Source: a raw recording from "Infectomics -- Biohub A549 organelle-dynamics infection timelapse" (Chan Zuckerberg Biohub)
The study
Live A549 human lung adenocarcinoma cells carrying fluorescent reporters were imaged in 3D over time on Mantis, a combined label-free and light-sheet microscope. Three conditions were filmed with this marker, 81 fields each: uninfected (well B2), Dengue virus at MOI 5 (B3) and Zika virus at MOI 5 (B4).

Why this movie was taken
It is one of the uninfected control fields (no virus or vehicle added), for comparison with the infected wells; it was not chosen for what it shows. Left: fluorescence, green = CAAX-mScarlet (plasma membrane), magenta = H2B-IFP (nucleus). Right: label-free phase of the same field, one plane. 0.260 µm per pixel; 11 frames, 120 min apart, from 5 h to 25 h after the other wells were infected (taking the archive's 'hours post perturbation' as the first frame). The fluorescence is a projection that may not span the cells' whole depth, shown at fixed contrast with gamma 0.7; the brightest parts can saturate. No bleaching, drift or focus correction was added. Fields of one well can overlap, so they are not independent replicates.

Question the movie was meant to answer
How do the shape, membrane, nuclei, number and arrangement of A549 cells behave over about 20 h without virus?

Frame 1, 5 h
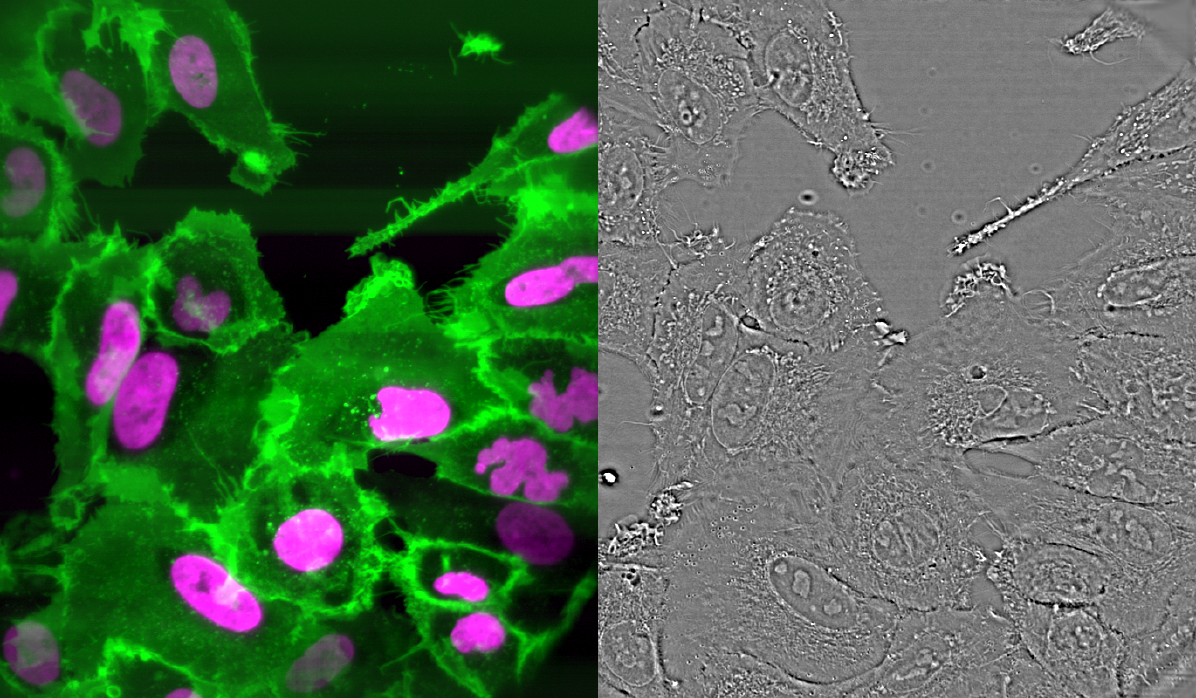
A549 cells are transformed alveolar epithelial cells that spread on the substrate, crawl, adhere loosely to neighbours and keep dividing while space and nutrients last. The CAAX tail is lipidated and anchors mScarlet to the inner face of the plasma membrane and to some internal membranes, so it reports edges, protrusions and vesicles. H2B-IFP sits in nucleosomes and reports chromatin, while phase shows nucleoli and granular cytoplasm without a label. This uninfected field sets the baseline of migration, division and death against which Dengue or Zika effects would be judged.

At 5 h the cells form an incomplete, well-spread sheet around open substrate, which takes up roughly 15% of the field. Cells bordering the gap have ruffled tips and fine spikes, probably a mix of filopodia and retraction fibres, and one stretches a long, thin process into the space. An anucleate membrane scrap in the gap is probably a fragment left by a cell. Most nuclei are smooth ovals in interphase, with nucleoli visible in phase, but several are lobed. One, beside a cluster of CAAX-positive vesicles (perhaps a crowded endosomal or Golgi region), looks merely indented in its saturated H2B signal, but phase shows a boundary that marks off a separate lobe. No nucleus shows a clear metaphase plate. Two small, compact nuclei in adjoining cells, with strong membrane signal between them, may be recent daughters. H2B signal varies widely, likely reflecting reporter expression and nuclear depth.

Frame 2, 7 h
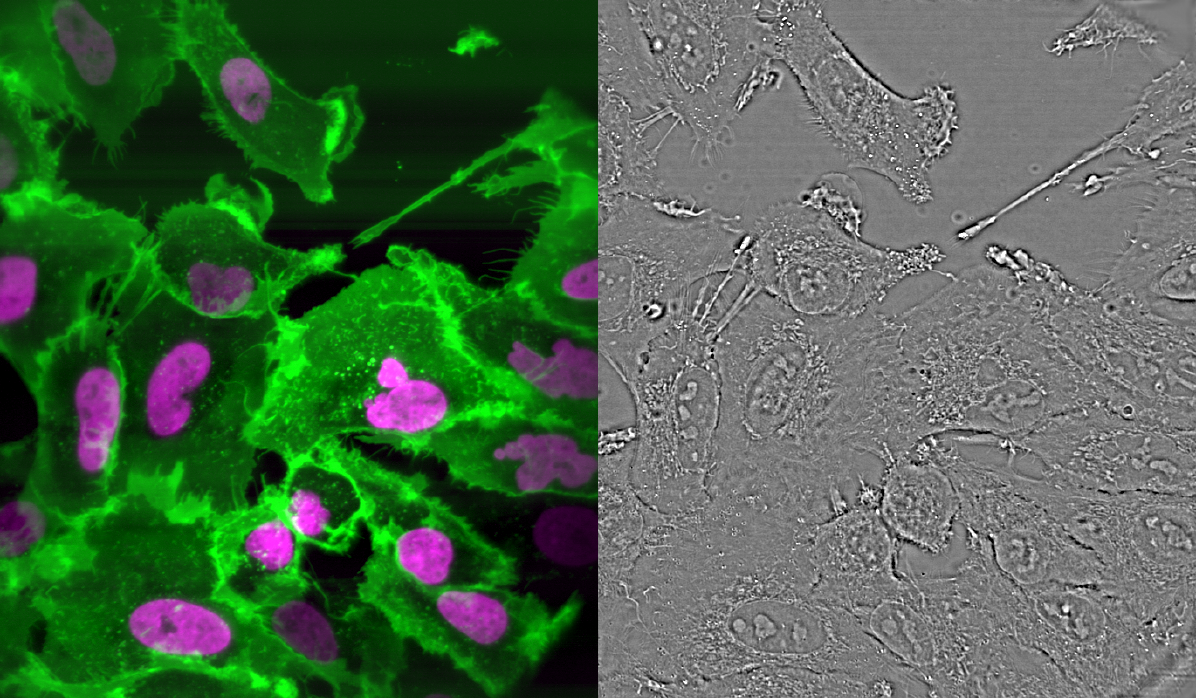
The round-nucleus cell in the middle of the sheet has divided within these 2 h. Its single large nucleus at 5 h is replaced by two small, compact nuclei in adjoining cells with strong CAAX signal at their boundary, so mitosis and at least most of cytokinesis fell between frames. The bare gaps around it, some already open at 5 h, have grown from roughly 105 to 175 µm², probably because the mother rounded up and pulled away from its neighbours. The suspected daughter pair from 5 h now has larger, rounder nuclei in flatter cells, supporting early G1 re-spreading.

Migration also continues. The upper border cell has advanced into the gap behind a broad, ruffled edge, and the lobed-nucleus cell below has moved, trailing taut fibres still attached to its neighbours. The thin process keeps its tip in place while its shaft narrows and its nucleus leaves the field, so the tip is an adhesion the cell holds on to rather than an advancing edge; whether it is a trailing tail or an anchor is still open.

The vesicle-rich cell's nucleus now shows its side lobe in H2B as well as in phase, with a small round bud and the vesicles still in its recess. The lobe was already outlined in phase at 5 h, so it is persistent; the chromatin remains interphase-like.

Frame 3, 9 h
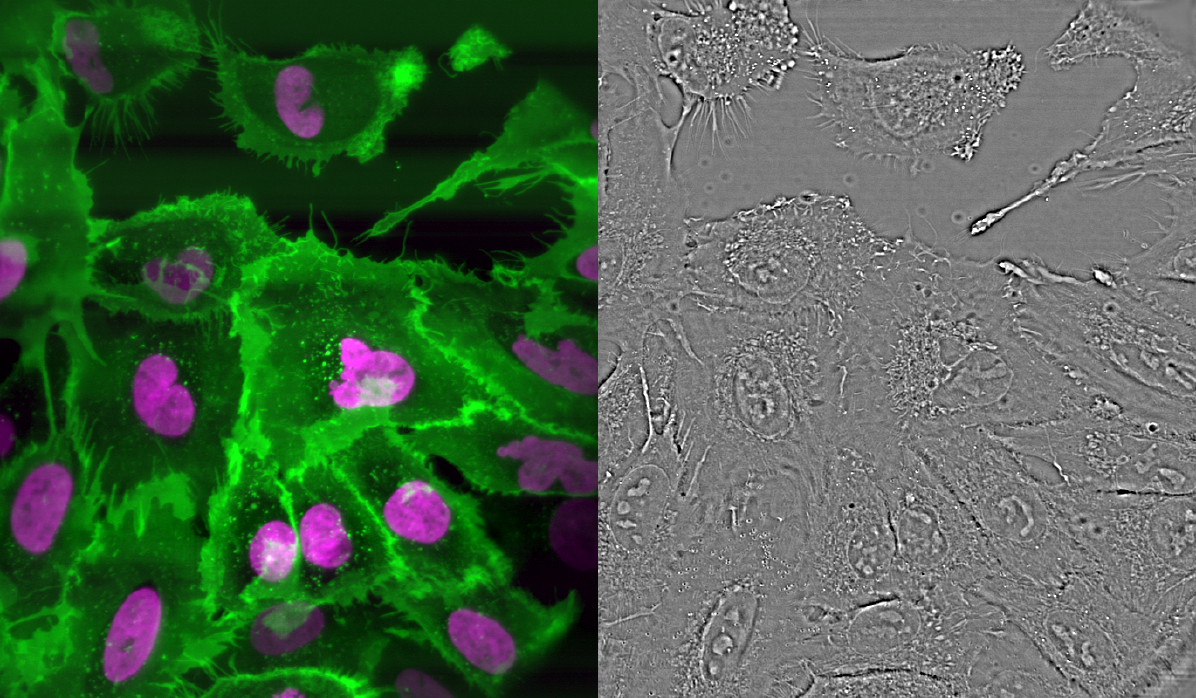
The new daughters have passed from the end of division into early interphase. Their nuclei are now larger, smoother ovals with distinct nucleoli in phase, consistent with chromatin decondensing and rRNA synthesis resuming. Both cells have flattened, a thin, straight CAAX boundary separates them, and they and their neighbours have closed nearly all of the gaps beside them. The older suspected pair has moved apart, its nuclei now nearly twice as far from each other, so any sisters soon migrate independently.

Another cell is probably in mitosis at the lower border. Only part of it lies in the field, but its visible chromatin is a bright, ragged cluster without a smooth nuclear outline, and phase gives the cell a thick, dark edge, as expected of a rounding cell.

The gap border is also being remodelled. The vesicle-rich cell and the lobed-nucleus cell have spread together, sealing the hole between them; the latter has lost its taut fibres and formed a broad, ruffled edge. The upper border cell has widened, and its nuclear H2B has become bean-shaped as the narrow slit seen at 7 h opened into a cleft. Its upper-left neighbour has drawn in, leaving long fibres that are probably retraction fibres. The stuck process keeps its tip.

The vesicle-rich cell's lobe looks more broadly joined in H2B, but phase still shows a boundary between lobe and main body, so the lobe probably overlaps the body rather than merging with it.

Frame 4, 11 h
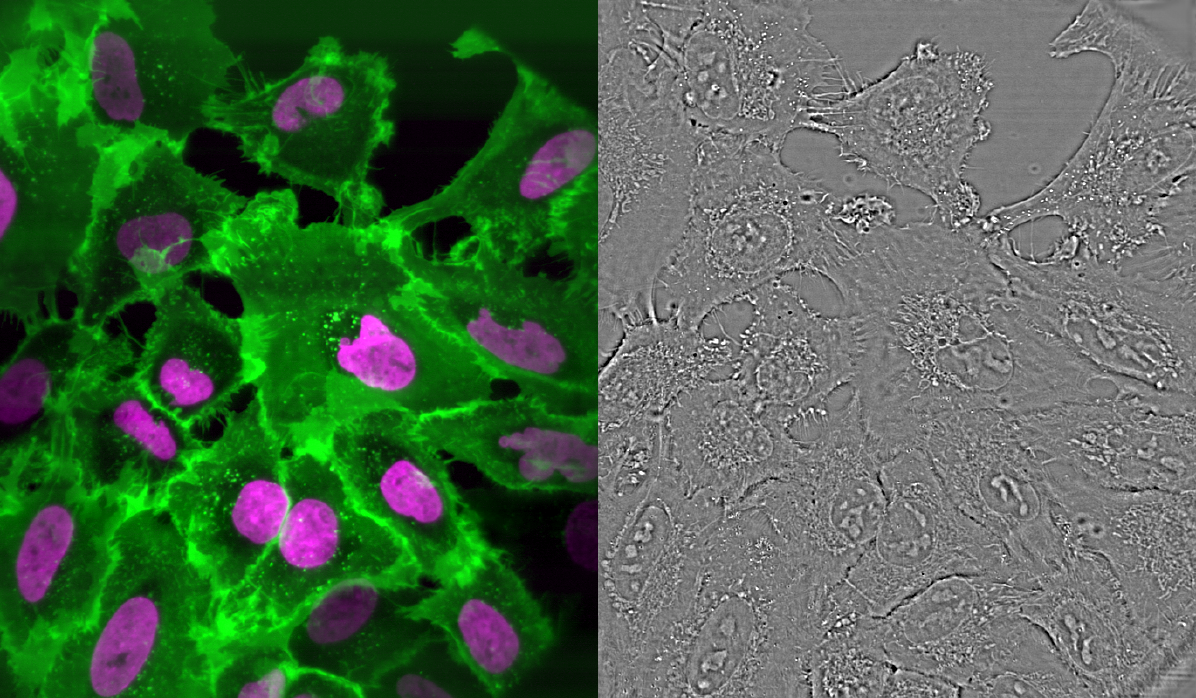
Two divisions have reached two nuclei in this interval. The cell just left of the vesicle-rich cell had one large, notched nucleus at 9 h; it now gives way to two small, compact nuclei in adjoining cells, with strong CAAX signal along their border. About 130 µm² of bare holes crossed by thin strands surround the pair where there was almost none at 9 h, consistent with rounding pulling the mother off loosely attached neighbours. At the lower border, two smooth nuclei, both cut by the field edge, now flank the place where ragged chromatin lay at 9 h, so that cell has probably divided too. The earlier daughters stay paired, but their nuclei have enlarged further, as expected for G1 growth.

The gap is closing by migration. The upper border cell has reached down to touch the sheet, the upper-left cell has re-spread, and its retracted edge now meets the lobed-nucleus cell. A cell body and nucleus have entered along the anchored process, which is now broad and joined to the sheet, and the same cell reaches the former membrane scrap. The anchored tip therefore probably acted as an adhesion along which the cell could move back in.

The vesicle-rich cell's nucleus keeps its prominent lobe and its small bud. The lobe looks broad-based in H2B, yet phase still draws a boundary across its base.

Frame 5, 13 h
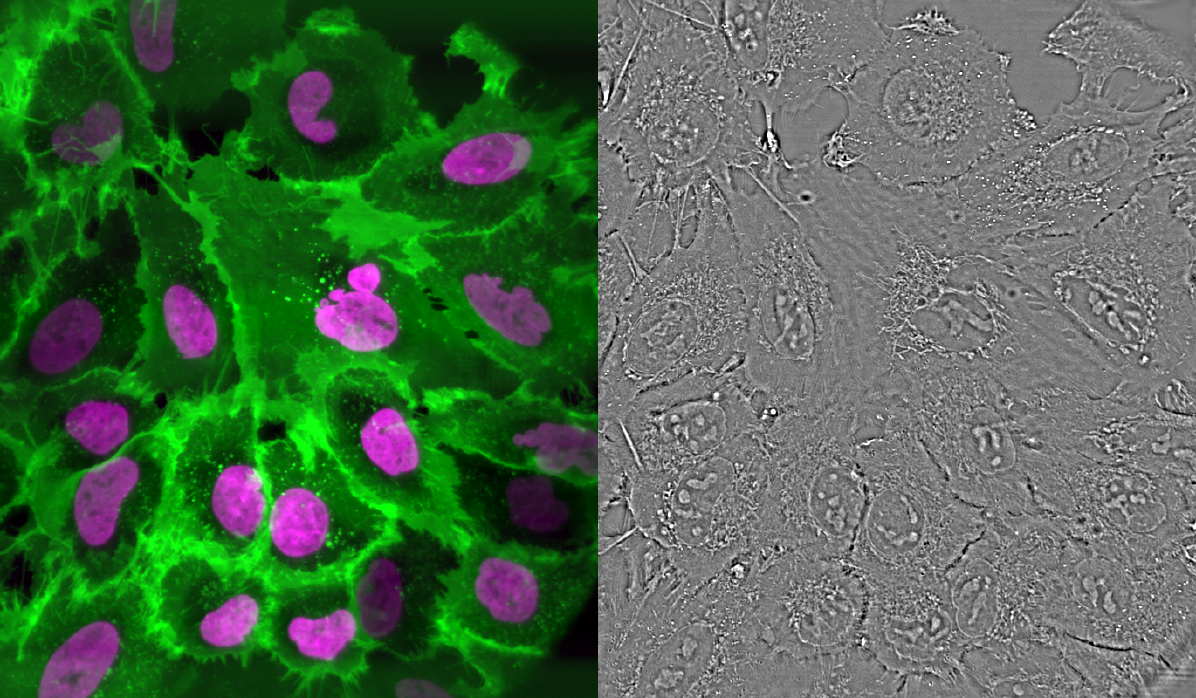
The sheet is becoming more continuous as cells re-spread and crawl, and bare substrate has fallen below 2% of the field. The 11 h daughters near the vesicle-rich cell are probably already separating: the upper one has elongated into space left by the lobed-nucleus cell, which moved up and outward, while the likely sister stays lower left. Their nuclei are larger and smoother, and nearly all the holes left by mitotic rounding have closed. The earlier pair still shares a border, so sisters do not separate on a fixed schedule.

The vesicle-rich cell now fills much of the former gap, and the upper border cell meets its right-hand neighbour. That neighbour's nucleus has moved further into the field while it keeps its hold at the former membrane scrap, compatible with cell-body translocation.

Two nuclei of similar size and H2B brightness have come fully into view near the lower border, in neighbouring cells. They are probably the daughters of the lower-border mitosis, now flattening and crawling into the field.

The vesicle-rich cell's lobe is now rounded and clearly set off from the main body on a narrow neck, with small buds nearby. The main chromatin remains interphase-like. A weakened lamina or cytoskeletal force could hold such a lobe, but neither is reported here, and separation is not established.

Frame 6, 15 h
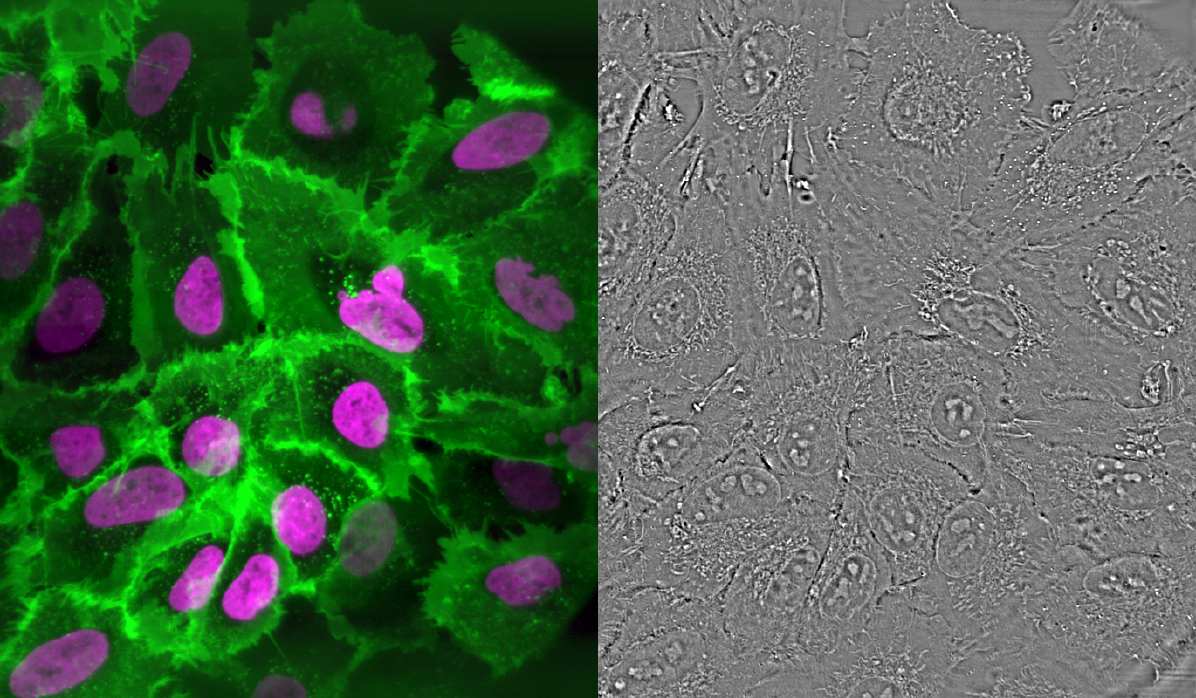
The sheet is rearranging mainly by cells sliding past one another; no nucleus shows mitotic chromatin. The 7 h daughters have now separated, one travelling roughly 16 µm up into the sheet while its sister stays put. The two bright-nucleus cells near the lower border, the likely sisters, have moved up and inward, and now lie closer together along a straight CAAX border. Beside them an elongated nucleus has turned nearly a quarter-turn, probably as its cell changed its axis to fit. At upper left, one cell has moved outward while its neighbour advances into the field.

The vesicle-rich cell's nuclear lobe remains attached, and phase still shows a boundary between it and the main body. Its apparent base is a little broader than at 13 h, but a lobe leaning onto the body would look the same in projection, so this shows persistence rather than a change in the neck.

The upper border cell's chromatin now appears as two masses with a dark cleft between them. Phase shows a clear nuclear edge on one side only; granular organelles fill the other. The cleft could be a deep fold packed with organelles, or a part of the nucleus that rises above the projected depth.

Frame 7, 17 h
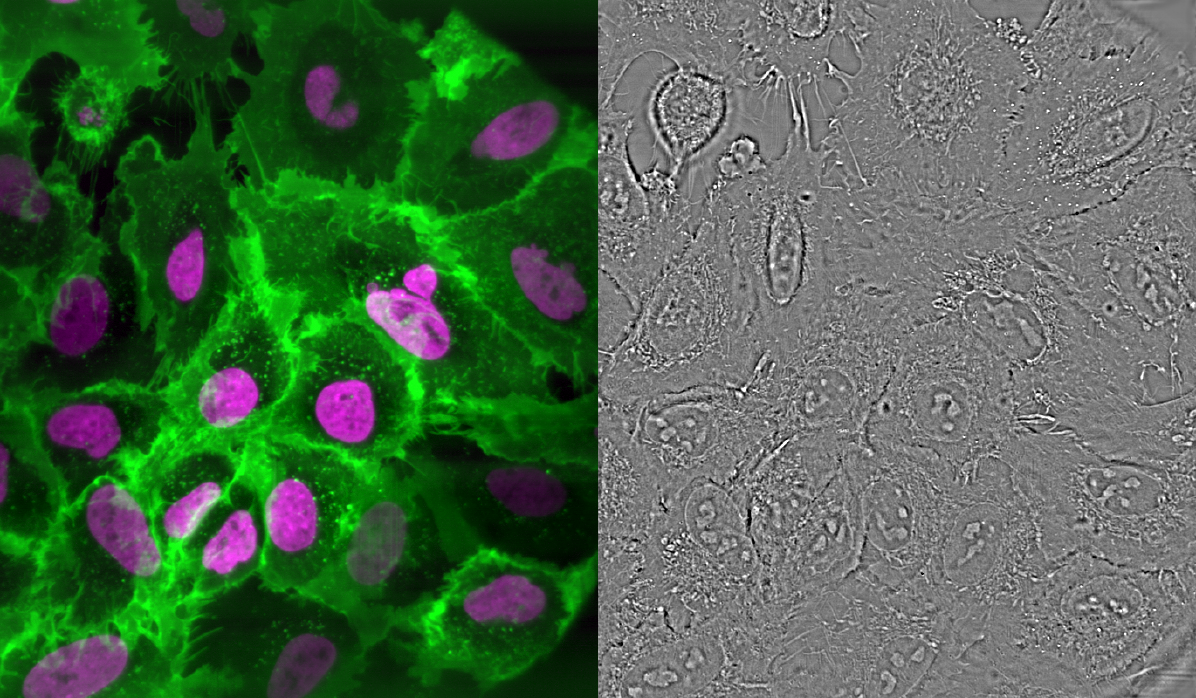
The upper-left part of the sheet has come apart again, because two cells there have given up their spread contacts. One has rounded up: phase shows a thick-edged sphere, and CAAX shows a small spiky body with fibres radiating over bare substrate. It is probably the dim-nucleus cell from the left edge, though a 2 h gap leaves that uncertain. Its H2B is a small group of separate bright clumps rather than a smooth nucleus, so mitosis is the likelier reading, with much of the chromatin probably above the projected depth. In another uninfected field of this well, a rounded cell with the same fibres and only a speck of H2B had become two flat cells 2 h later. Chromatin fragmentation in a dying cell could still look like this. Its neighbour has pulled upward, leaving long fibres anchored to the elongated 11 h daughter. That daughter has spread a ruffled margin along the gap, and its nucleus is narrower in both channels, probably squeezed as the cell elongates.

Lower down, the likely sister pair stays together while moving up and inward, and the adjacent elongated nucleus has turned again, so local reorganization continues.

The vesicle-rich cell's lobe again hangs by a narrow neck at one corner, with the gap to the main body visible.

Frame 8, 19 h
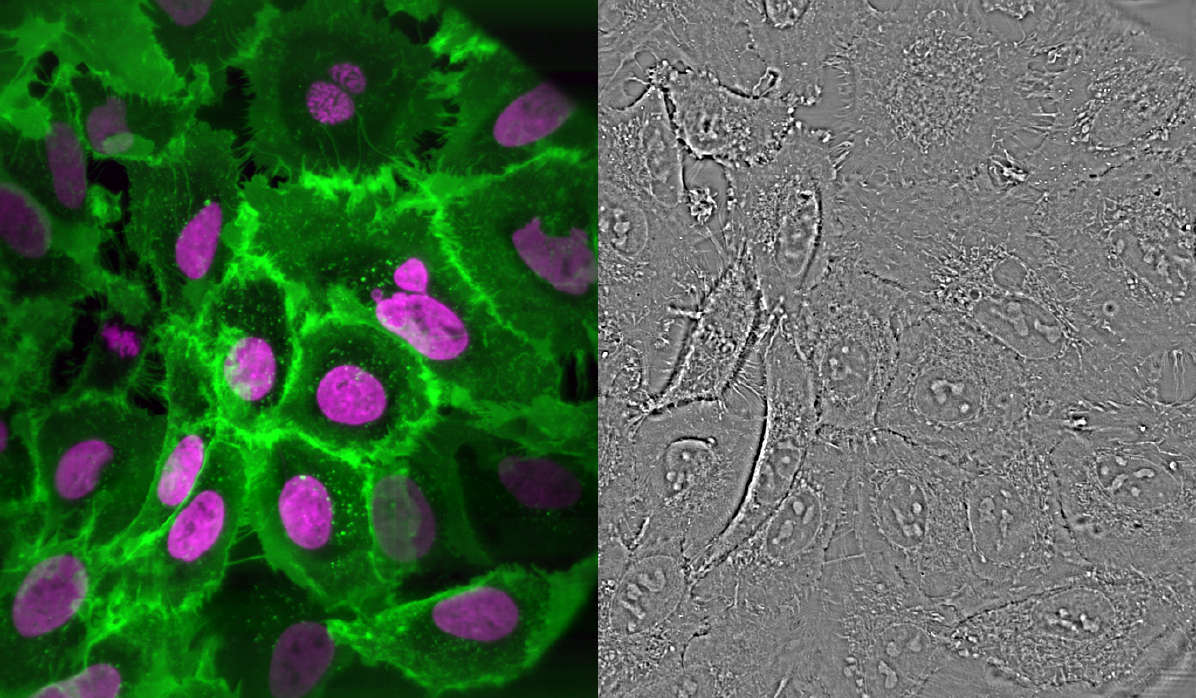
Mitosis is the main event. At the left of the sheet, one cell's H2B has condensed into a ragged bar with no smooth nuclear outline, fitting late prometaphase or metaphase, the clearest chromosome plate so far. Its body has contracted into a thick-edged, angular shape in phase, with retraction fibres spanning fresh gaps to its neighbours. It is probably the cell that held the dim oval nucleus there at 17 h.

The upper border cell is entering mitosis too: both of its chromatin masses have condensed into short threads, as in prophase, while the cell is still flat and has no furrow. Two masses do not mean two daughters here, because the nucleus was already cleft before; probably both lobes of one nucleus are condensing together.

At upper left, the 17 h sphere has gone and two dim nuclei of similar brightness occupy re-spreading cells nearby, in addition to the neighbours' nuclei. This makes a completed division probable and death unlikely, though re-spreading plus migration of another cell is also possible.

The likely sister pair remains together, now elongated in parallel. The vesicle-rich cell's lobe persists on a narrow neck.

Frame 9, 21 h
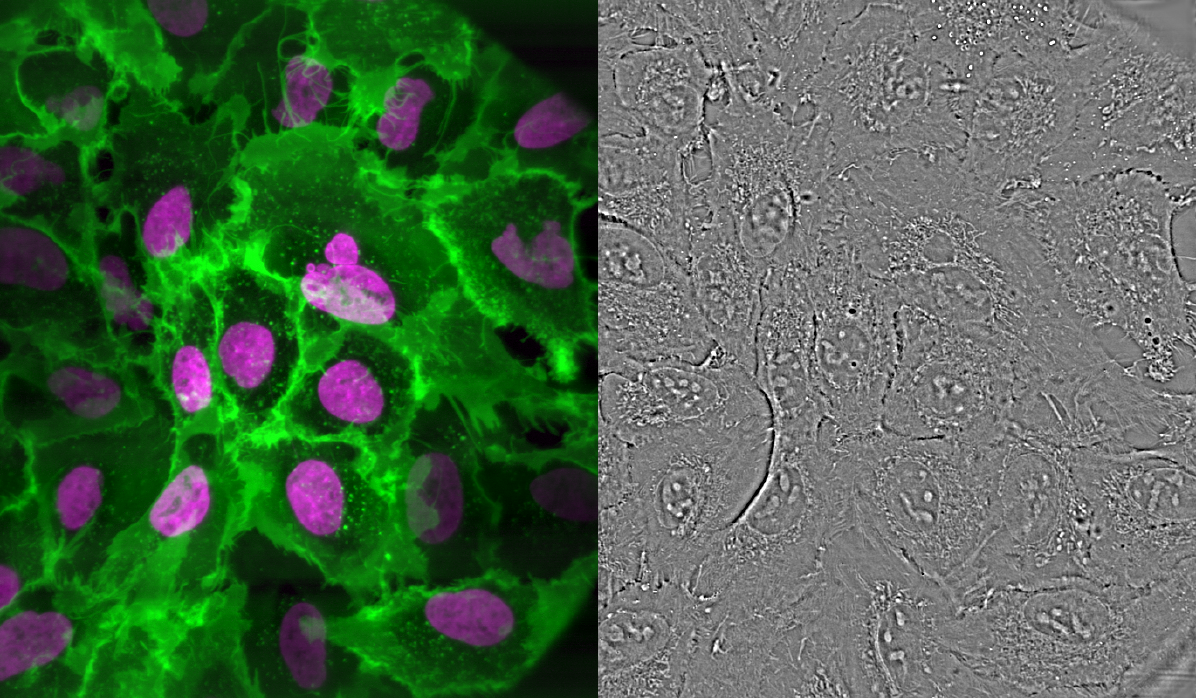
Both mitoses seen at 19 h appear to have finished within these 2 h. Where the upper border cell's condensing chromatin lay, two interphase nuclei now sit about 26 µm apart in flat, re-spread cells, confirming that it had been in prophase. Both daughter nuclei are folded and lobed. A small linear structure between them in phase could be a midbody remnant. At the left, the condensed bar is replaced by two dim nuclei, one irregular and one oval, probably its daughters. Most holes around that mother have closed, as daughters and neighbours rebuild contacts. With the two divisions that ended by 11 h, the 7 h one and the probable one at upper left, six clear or probable divisions have now finished.

The likely sister pair near the lower left has now split: the upper cell has slid about 23 µm upward between neighbours, doubling the nuclear spacing. The vesicle-rich cell's nucleus has shifted nearly 20 µm toward the sheet's left side, its lobe and buds still present, so the deformation persists through migration.

New gaps open at the right, where a cell has drawn in its lower margin without visible mitotic chromatin, suggesting migratory retraction.

